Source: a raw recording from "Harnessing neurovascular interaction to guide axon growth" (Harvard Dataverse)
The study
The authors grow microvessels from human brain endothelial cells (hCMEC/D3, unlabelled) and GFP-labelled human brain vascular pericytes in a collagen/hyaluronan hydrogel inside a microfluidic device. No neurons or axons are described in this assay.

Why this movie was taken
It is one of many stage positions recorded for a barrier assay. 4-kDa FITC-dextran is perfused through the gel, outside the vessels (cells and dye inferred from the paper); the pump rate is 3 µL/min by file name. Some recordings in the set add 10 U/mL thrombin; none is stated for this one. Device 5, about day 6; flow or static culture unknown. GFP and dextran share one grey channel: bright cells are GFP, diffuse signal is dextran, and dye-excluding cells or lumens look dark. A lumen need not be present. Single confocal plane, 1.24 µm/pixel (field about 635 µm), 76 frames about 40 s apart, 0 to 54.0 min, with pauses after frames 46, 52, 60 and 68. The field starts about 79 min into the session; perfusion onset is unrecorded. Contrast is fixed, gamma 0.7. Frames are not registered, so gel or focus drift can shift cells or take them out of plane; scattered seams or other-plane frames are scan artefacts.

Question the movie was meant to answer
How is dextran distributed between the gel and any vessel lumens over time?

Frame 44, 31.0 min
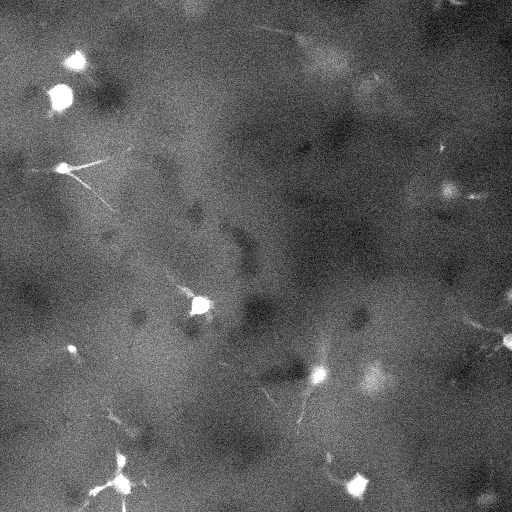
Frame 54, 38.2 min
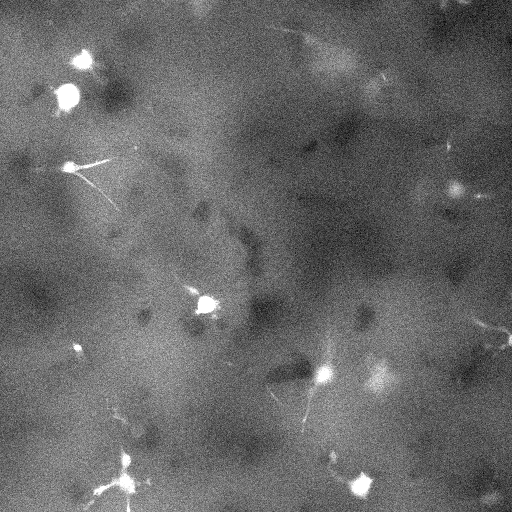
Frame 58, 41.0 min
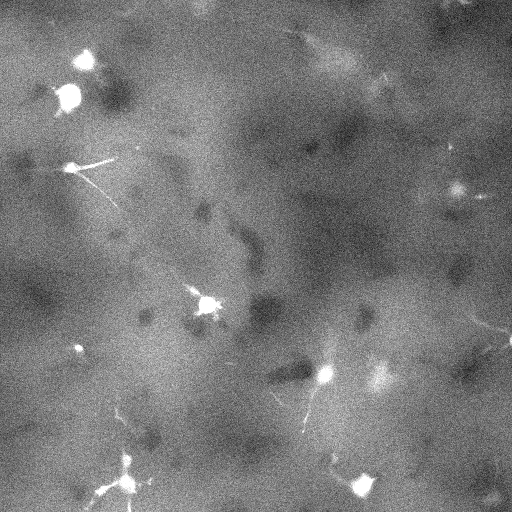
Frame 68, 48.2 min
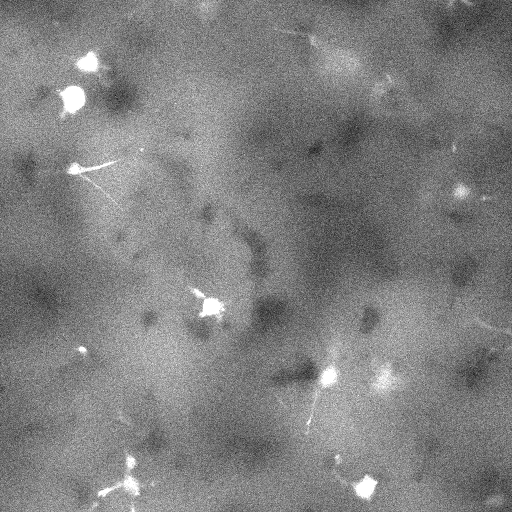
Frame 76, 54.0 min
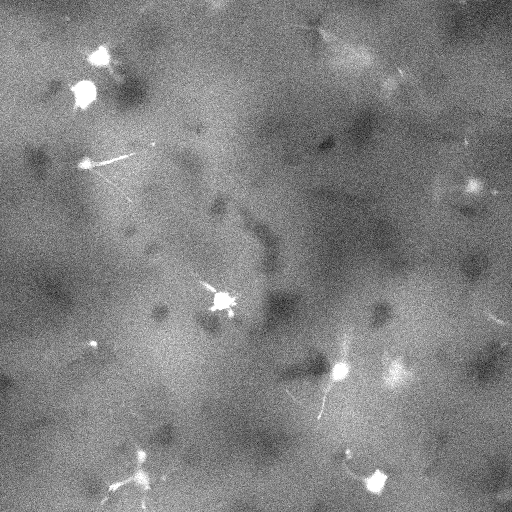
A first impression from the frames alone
Dextran surge starts together with uneven gel displacement and near a recording pause. Seen: after about 25% gain in 31 min, the gel's diffuse signal gains about half again between roughly 37 and 44 min. Between 36.7 and 38.2 min cells shift by about 7 µm near the upper pericyte pair but only about 4 µm near the branched pericyte. The background places a recording pause after frame 52, labelled 36.7 min, which is where the displacement and steep rise begin. Inference: a pressure or flow change at that moment could both strain the soft gel and drive dye by convection. An operator action during the pause could be the trigger. Labels are worked out from frame number, so a pause inside the rise could also distort the apparent front speed of 5–8 µm/s. The front passes after the pause, so its lag across the field is less affected than its onset.

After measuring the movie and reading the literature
A push shifts the gel; dye follows
In one device, after nearly two hours of slow dye seepage, the soft cell-filled gel was sheared by a few micrometres in all four fields viewed within about a minute, and a wave of dye then reached those fields over the next several minutes, probably because fluid pressure or flow suddenly rose.

The cause cannot be tested here: there is no pressure or pump log, no true timestamps, and one event in one device. What can be tested is whether the gel strained and whether dye surged, and both hold.

In field 17 the dye signal crept up 30% in 31 minutes, then rose from 63 to 89 (linearised) between frames 52 and 60 and flattened. The front crossed from lower left to upper right at about 6 um/s. Cells meanwhile moved in +x, 6.7 um at the upper left but 4.2 um at the lower left. The first reader saw both correctly.

Three sister fields from the same session repeat the pair, giving 4 of 4 fields. Shear rose well beyond the earlier frame-to-frame variation in each, but with opposite sign in field 13, whose dark top margin moves least. A stage shift or scan skew would hardly do that; a soft gel held at its edges and pushed along its channel would. That anchoring is inferred. Dye arrived in turn, with half-rise at 118.6, 118.7, 120.5 and 126.7 min in fields 17, 13, 04 and 06. Field 06's right side was still at or below baseline when field 17 had nearly finished rising, which argues strongly against a lamp or gain change.

The shear disappeared for one frame and returned in fields 17 and 13. I read this as elastic recoil on a brief pressure loss. It was not seen in fields 04 and 06 under the same time label, so it counts for 2 of 4.

Several results limit the story. Field 06's dye lagged its strain by minutes and moved more slowly; its first frame after the pause is unreadable. Field 13's front is poorly planar. A second shear rise at about 126-127 min, in 4 of 4 fields, came inside a recording and brought no new surge in three fields already at plateau. Most of the later motion is rigid. Of four pauses only one precedes a strain step, and field 04's nearly unstrained first frame suggests the push came just after recording resumed. An operator action is thus possible but no better supported than a bubble or blockage clearing. A richer dye batch could have added brightness.

Earlier, filling did not speed up after the labelled change from 1 to 3 uL/min in 3 of 3 fields, and no shear step occurred. The labelled flow was therefore probably not convecting dye here.

The source paper passages read report no such event. The nearest opened paper, PMC10539030, already states that interstitial flow convects solute and drags on the matrix. What remains is an instructive case: permeability estimates spanning such a step would be unsafe.

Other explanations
1. Lamp, detector gain or display change. Against: f06 stayed at 0.95-1.00x while f17's left reached 1.08-1.12x, and f06's right edge was 0.93-0.99x until 124.4. Probability about 0.01.
2. Stage or focus shift. Against for the step: shift varies across the field with opposite sign in 1 of 4 fields, and reverses in 2 of 4. For: about 1 px rigid part remains in frame 55, and later motion is mostly rigid. A focus change into a differently displaced plane cannot be fully excluded with one plane. Probability about 0.05 for the step.
3. Scan skew while the stage settles. Against: opposite gradient in f13; stable pre-step frames (SD 0.15-0.31 px). Probability about 0.02.
4. A richer dextran batch with unchanged flow. For: gives the same plateau (1.4-1.9x). Against: would not shear the gel. About 0.06 alone; as an added contributor alongside a flow step it cannot be excluded and is plausible (about 0.2).
5. Cell contraction. Against: +x in 4 of 4 fields within about two cycles. Probability about 0.01.
6. Strain itself raises permeability and so speeds delivery. Untestable without pressure data; about 0.05.

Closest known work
PMC10539030 (opened), the nearest: collagen hydrogel in a microfluidic device under known pressure; flow measured by FRAP of dextran and related by Darcy's law; states that interstitial flow convects solutes and drags on the solid matrix in poroelastic gels. Same: the mechanism. Different: controlled pressure; no gel displacement map or dye front found in the passages read. Left as new: only a joint record of sheared gel and dye front in one brain-microvessel pilot.
PMC7617951 (opened): advective-diffusive transport in a hydrogel chip; bubbles eliminated; advection departed from the set resistance, attributed by its authors to wall deformation and hysteresis. No sudden front found in passages read.
PMC8912726 (opened): abstract says interstitial flow exerts matrix strain; none measured in passages read.
PMC10673418 (abstract only): compliant chips lengthen settling of syringe-pump flow; no gel.
PMC6979590 (abstract only): poroelastic flow-plus-deformation theory.
PMC6379421 (source): same gel, dye and imaging, not this event.

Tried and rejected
First registration script failed on an unsupported argument (nothing used); replaced by normalised cross-correlation on three tile grids, which agree. Whole-field phase correlation mixes rigid shift and shear and was not used for strain. On the requested check I withdrew the statement that later motion holds no strain: a check shows a second shear rise in 4 of 4 fields. I also withdrew recoil as a property of all fields (2 of 4). Lamp/gain, scan skew and stage-only shift were tested and disfavoured. No shear step beyond drift across the pump-rate change; a roughly 6 px dy shift at 68-70 min is separate. RAW DATA: no averaging or projection was applied in the movie; it is a single plane with fixed contrast. Joining files at pauses could hide or misdate onset by up to 1.6 min but cannot create opposite gradients or the later ordered fronts. Unregistered frames create the rigid part. I masked view-change frames when fitting fronts; the 75% threshold gives unreliable planes in f17 and f13.

